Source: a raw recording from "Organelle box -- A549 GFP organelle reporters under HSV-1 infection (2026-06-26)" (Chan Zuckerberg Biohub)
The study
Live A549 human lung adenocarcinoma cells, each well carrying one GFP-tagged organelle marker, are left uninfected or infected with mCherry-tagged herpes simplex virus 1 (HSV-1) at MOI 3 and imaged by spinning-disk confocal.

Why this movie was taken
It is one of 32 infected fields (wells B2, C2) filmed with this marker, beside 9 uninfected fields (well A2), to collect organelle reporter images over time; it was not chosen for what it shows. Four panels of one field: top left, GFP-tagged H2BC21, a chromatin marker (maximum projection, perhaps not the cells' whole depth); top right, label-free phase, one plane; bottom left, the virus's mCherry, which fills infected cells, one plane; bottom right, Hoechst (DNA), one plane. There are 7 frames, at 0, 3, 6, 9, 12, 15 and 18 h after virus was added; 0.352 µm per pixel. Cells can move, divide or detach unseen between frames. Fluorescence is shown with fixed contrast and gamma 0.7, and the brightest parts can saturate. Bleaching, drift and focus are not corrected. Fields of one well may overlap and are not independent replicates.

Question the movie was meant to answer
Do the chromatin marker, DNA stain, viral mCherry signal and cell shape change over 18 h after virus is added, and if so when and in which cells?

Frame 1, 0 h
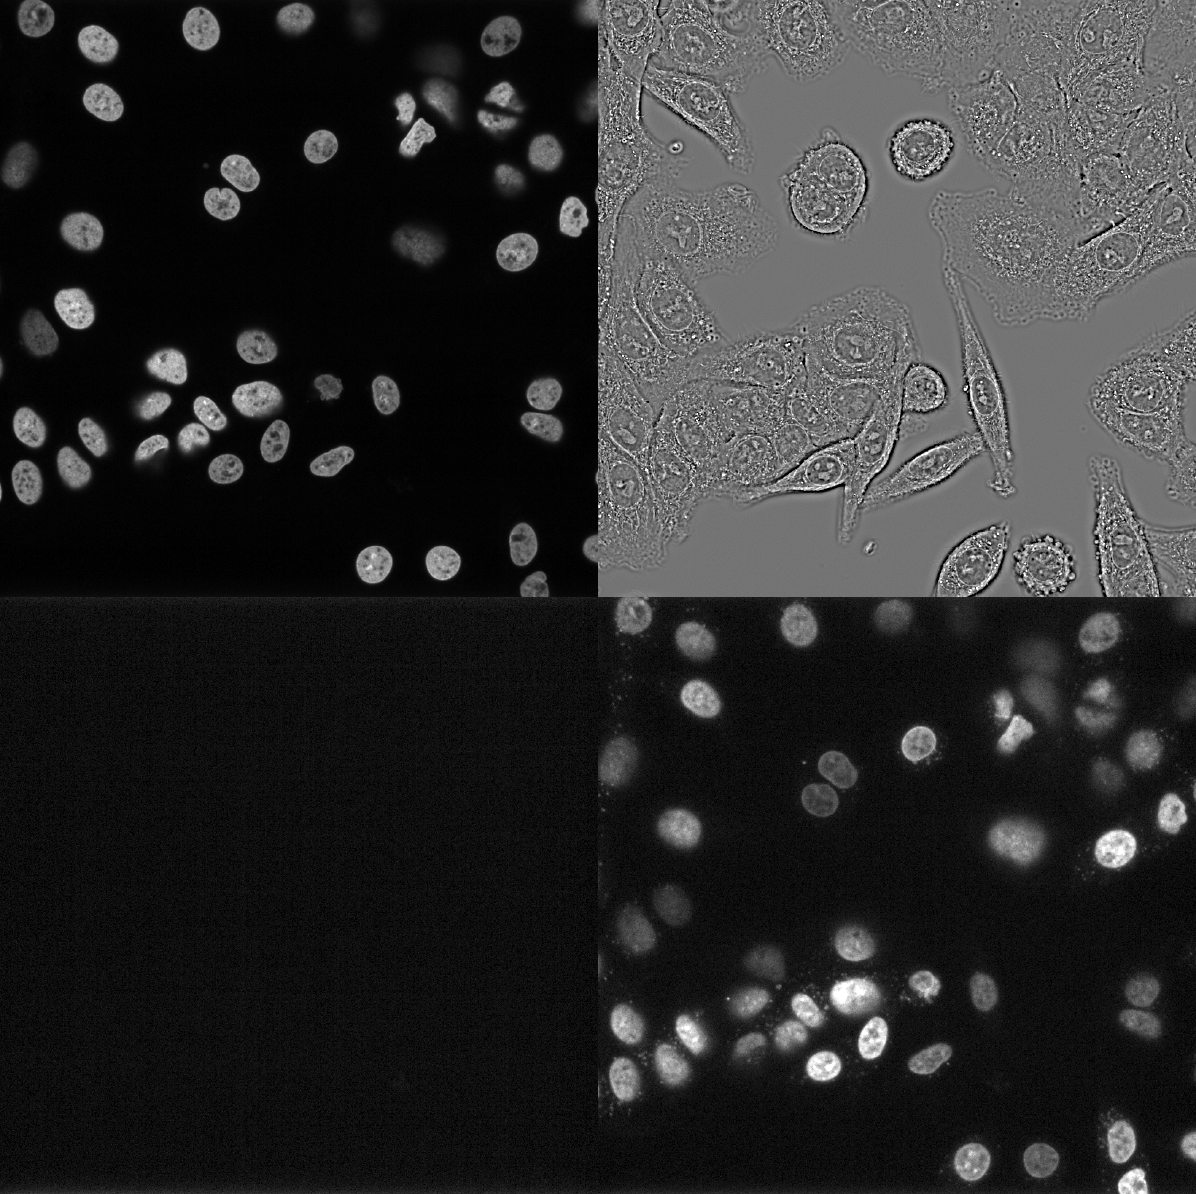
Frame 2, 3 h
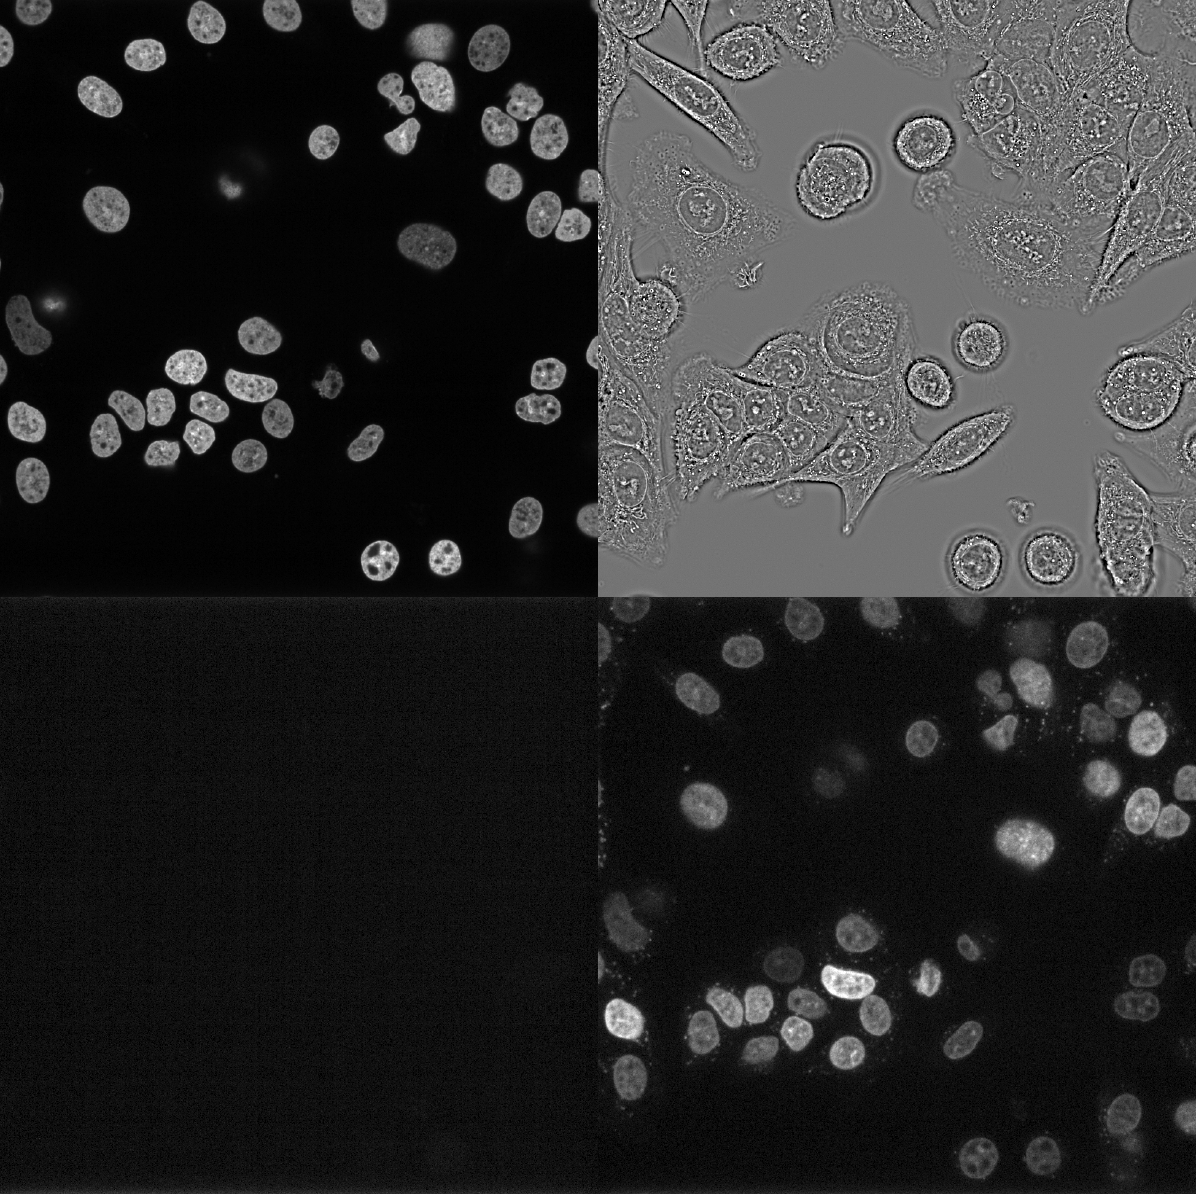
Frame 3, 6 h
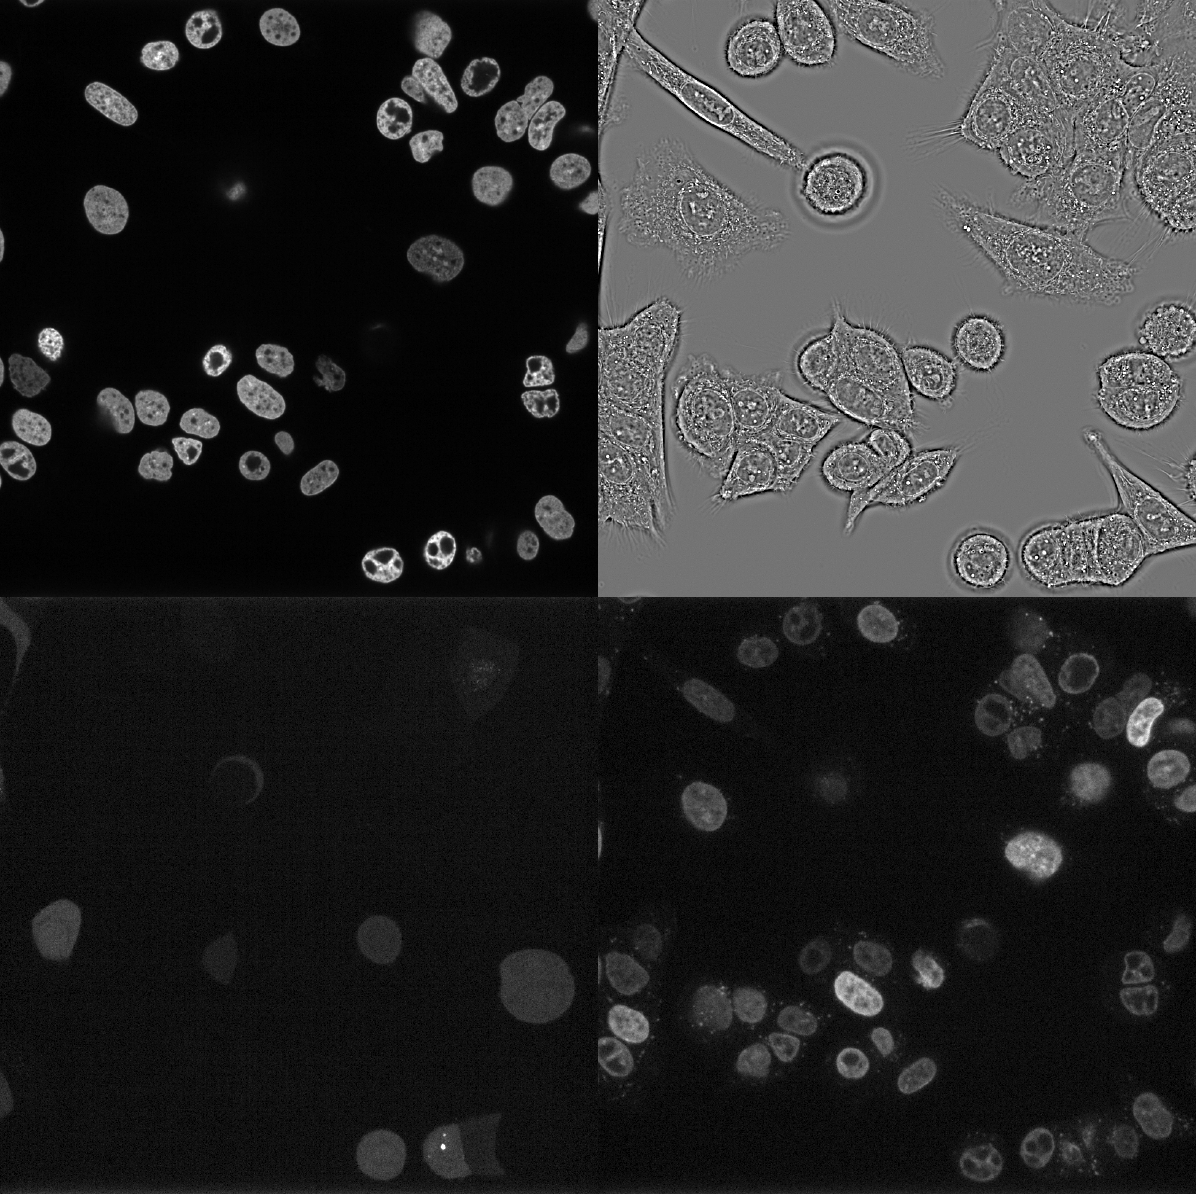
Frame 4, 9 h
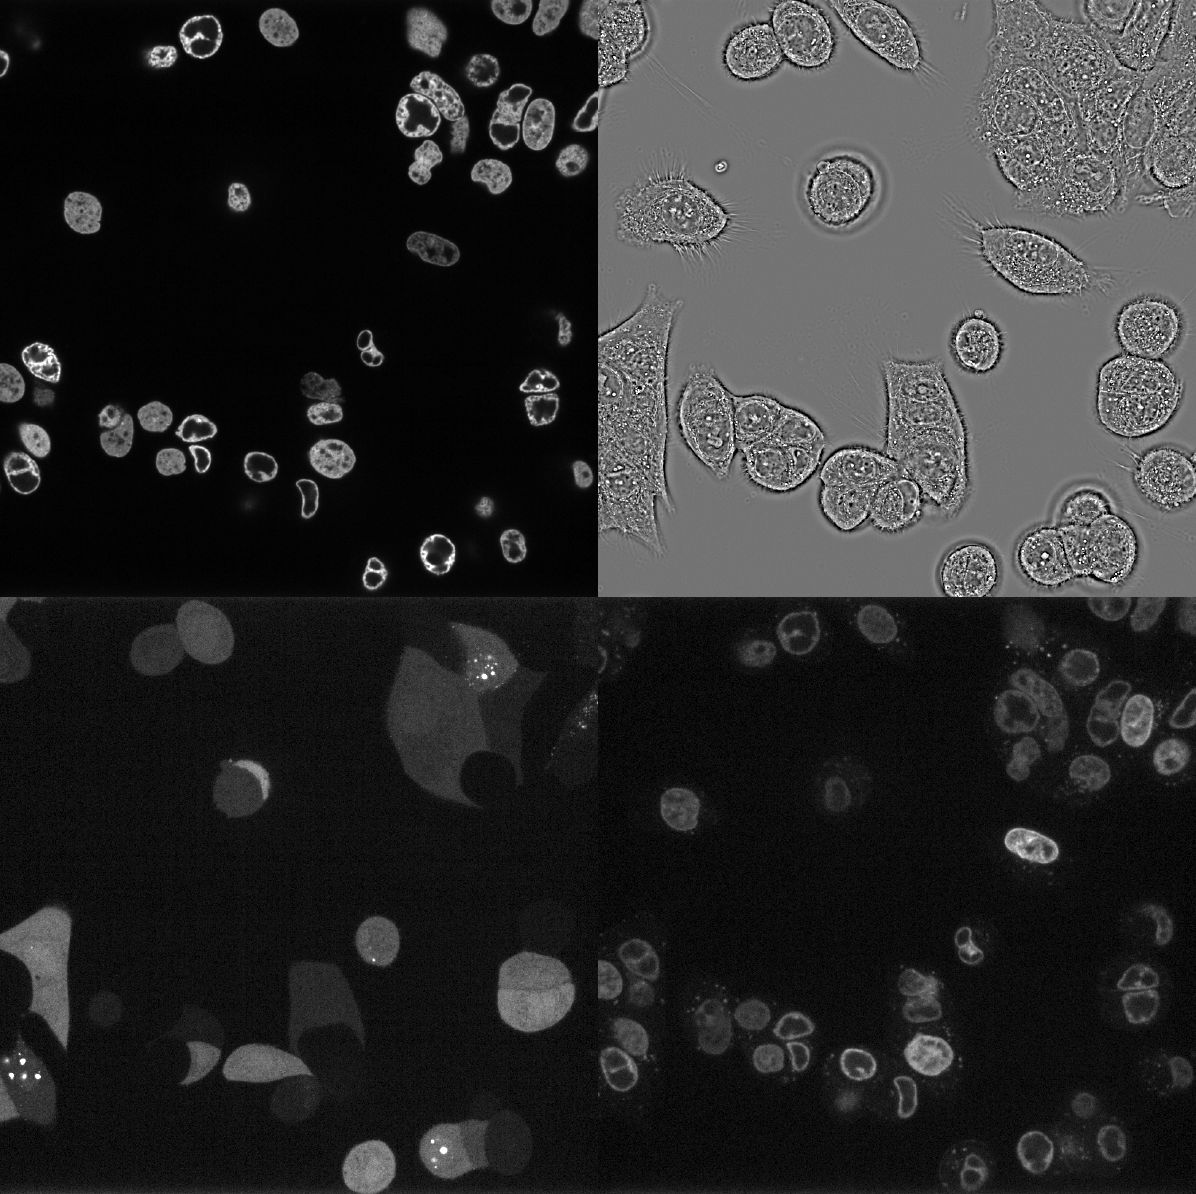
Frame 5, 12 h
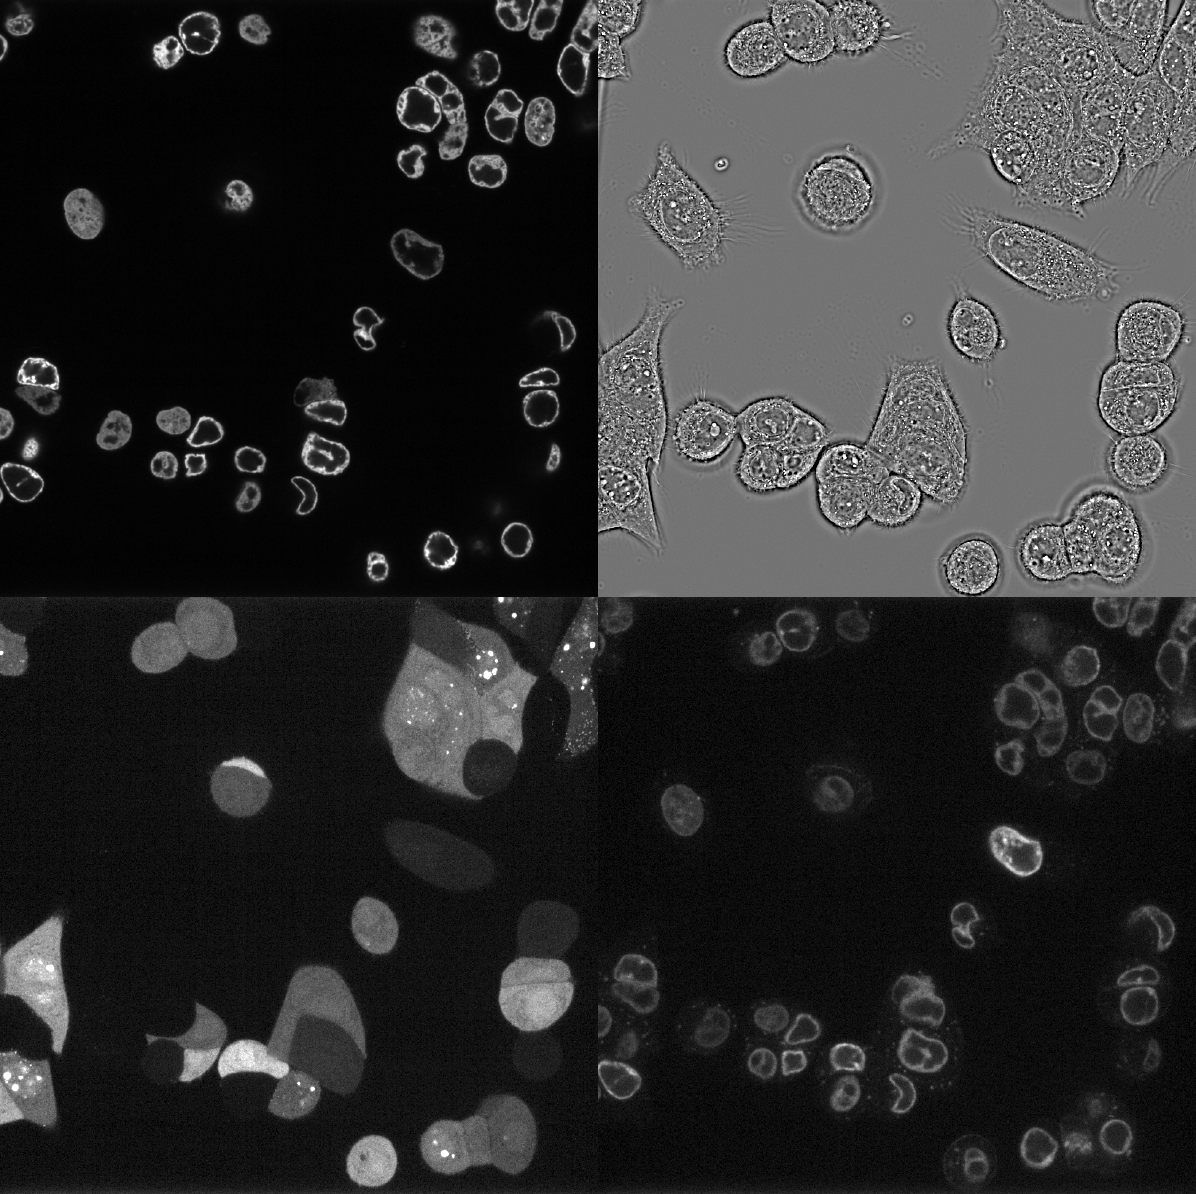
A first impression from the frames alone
Possible cell-in-cell structure: a crescent-shaped, strongly expressing cell around a round cell that turns on later. Seen: the body has two nuclei at 0 h. At 6 h only a thin arc carries mCherry. At 9 and 12 h a bright cap abuts a round body that brightens more slowly, with a sharp step between them. The cap lies at the upper right at 9 h, at the top at 12 h, is absent from the plane at 15 h, and is back at the upper left at 18 h, while phase shows a single round outline. Known: in entosis and other cell-in-cell structures the outer cell's cytoplasm is pushed into a crescent around a spherical inner cell. Inference: an outer infected cell may hold an inner cell that expresses later, and the whole body slowly turns. If so, the inner cell may have been shielded from the inoculum or infected from its host. Two simply apposed cells, one capping the other, remain possible. The two nuclei at 0 h mean the arrangement probably predates infection.

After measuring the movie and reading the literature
Crescent-shaped infected cell partly wraps a neighbour
In one body, a bright crescent of virus reporter around a dimmer round cell is real and probably marks two cells that switched on at different times, but in the imaged plane part of the dimmer cell's edge is uncovered in all four frames that show the crescent, so two rounded cells pressed together is likelier than one sealed inside the other.

The decisive test cannot be run: mCherry is a single slice, so nobody can see from this movie whether the crescent cell covers the top and bottom of the round cell. What follows concerns one body in one plane.

The observation holds. mCherry is absent at 0 and 3 h. A bright cap appears beside a dimmer round body at 6, 9, 12 and 18 h, four of the five later frames, and is missing at 15 h. The cap is 9.9, 5.1, 3.9 and 2.3 times brighter than the body. It is not saturated, and phase shows a boundary along the step at 9 and 12 h. Since the reporter fills infected cells, two membrane-bound cells are the likeliest source. The projection cannot have made the crescent, because mCherry is not projected, and no averaging is described. A single slice, however, can make any cap look like a crescent and make it vanish, and 3 h gaps hide how it moved.

Sealing one cell inside the other is poorly supported. At 0 h the nuclei lie side by side, both full-sized; the wrapped shape is first seen at 6 h. On the cap-free part of the edge, 115° at 6 h and 200-225° later, there is no film of 0.25 µm or more in 4 of 4 cap frames, while a simulated film of that thickness was recovered each time. A film near 0.1 µm could be missed.

Other wells give context. Three of three infected movies contain concave bright cells against dim rounded ones. Of three pairs followed, none showed a closed ring, and one, in B2_0, opened from a crescent into two stacked cells. Thus a crescent need not mean engulfment, though two of the three never separated.

Some evidence points the other way. The arc is 210° at 6 h, a deep wrap. The outline is single at 0 h. No nucleus is found in the cap, perhaps because chromatin left the imaged depth. The B2_0 example wraps less tightly. A round disc inside a bright mass elsewhere in the main field remains unresolved.

Late expression needs no shielding: nine hand-picked pairs in this field differ up to 39-fold at 12 h, and mCherry HSV-1 onset differs by more than 3 h between Vero cells at MOI 5 (PMC5671993). In published entosis the inner cell is fully covered and the outer nucleus is crescent-shaped (PMC5624876).

I favour two apposed, rounded cells with staggered expression (80%), then an open cup (12%), full enclosure (4%) and one uneven cell (3%). Cause, route of infection and shielding are untested.

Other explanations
1) Partial engulfment, an open cup that never closes or later recedes: about 12%. For: 210° arc at 6 h, shrinking to about 110°. Against: side-by-side nuclei at 0 h; one slice cannot separate it from moulding. 2) Complete cell-in-cell (entosis): about 4%. For: round cell, crescent cytoplasm, mostly single outline. Against: no film of 0.25 µm or more on the far side in 4 of 4 cap frames, no crescent nucleus seen, cap gone from the plane at 15 h. A film near 0.1 µm would escape. 3) One binucleate cell with a bleb or uneven reporter: about 3%. For: single outline at 0 h, no nucleus in the cap. Against: a freely filling reporter should not hold a step for 12 h. 4) Display or optical artefact: below 1%; unsaturated, present in four frames, and the step matches a phase boundary. Whole-body turning, cap sliding and a shifted slice cannot be told apart at 3 h sampling.

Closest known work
Nearest opened for the idea: PMC5624876 (passages), entosis in A431 and MCF7. Same: a round cell beside displaced outer cytoplasm. Differs: inner cells are fully covered and the outer nucleus is crescent-shaped, neither seen here. Nearest opened for timing: PMC5671993 (passages), mCherry HSV-1 in Vero cells at MOI 5, onset differing by more than 3 h between cells. Same: staggered onset at similar MOI. Differs: cell line, and in the passages read nothing on capped pairs. Left as new: only one example of an infected pair with cap geometry, not a mechanism. Not opened: PMC5505699 (mitotic rounding permits entosis), PMC10907354 (crescent outer nucleus), PMC3312246 (herpesvirus uptake by nonprofessional phagocytosis; virus, not cells). Searches for HSV or EBV with cell-in-cell returned no HSV-1 cell-in-cell paper; that is a limited search, and EBV in-cell infection is a recalled lead not retrieved.

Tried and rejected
Automatic cap/body splitting failed at 6, 15 and 18 h; polar profiles with hand-placed centres replaced it. The 85° 'arc' at 15 h is threshold noise (ratio 1.1). The first far-edge test used a fixed sector at 6 and 9 h only (-0.06 ± 0.04 and -0.13 ± 0.02; injected 0.25 µm read 0.17 and 0.12); a check repeated it in all four cap frames. Its negative baselines reflect edge fall-off and hide films near 0.1 µm. Nine touching or nearby pairs at 12 h, hand-picked and including this one, differ 1.0- to 39-fold, four above 6; they are not a random sample and do not test the 9.9 ratio at 6 h. The summed GFP in a fixed box fell from 792k to 113k at 3 h and 74k at 6 h, then 124-263k: chromatin probably left the imaged depth, so nuclear loss is not claimed. A bar in the round cell's nucleus at 12-18 h (one nucleus or two) is unresolved. The earlier remark that no full ring was noticed in other movies is narrowed to the pairs followed.

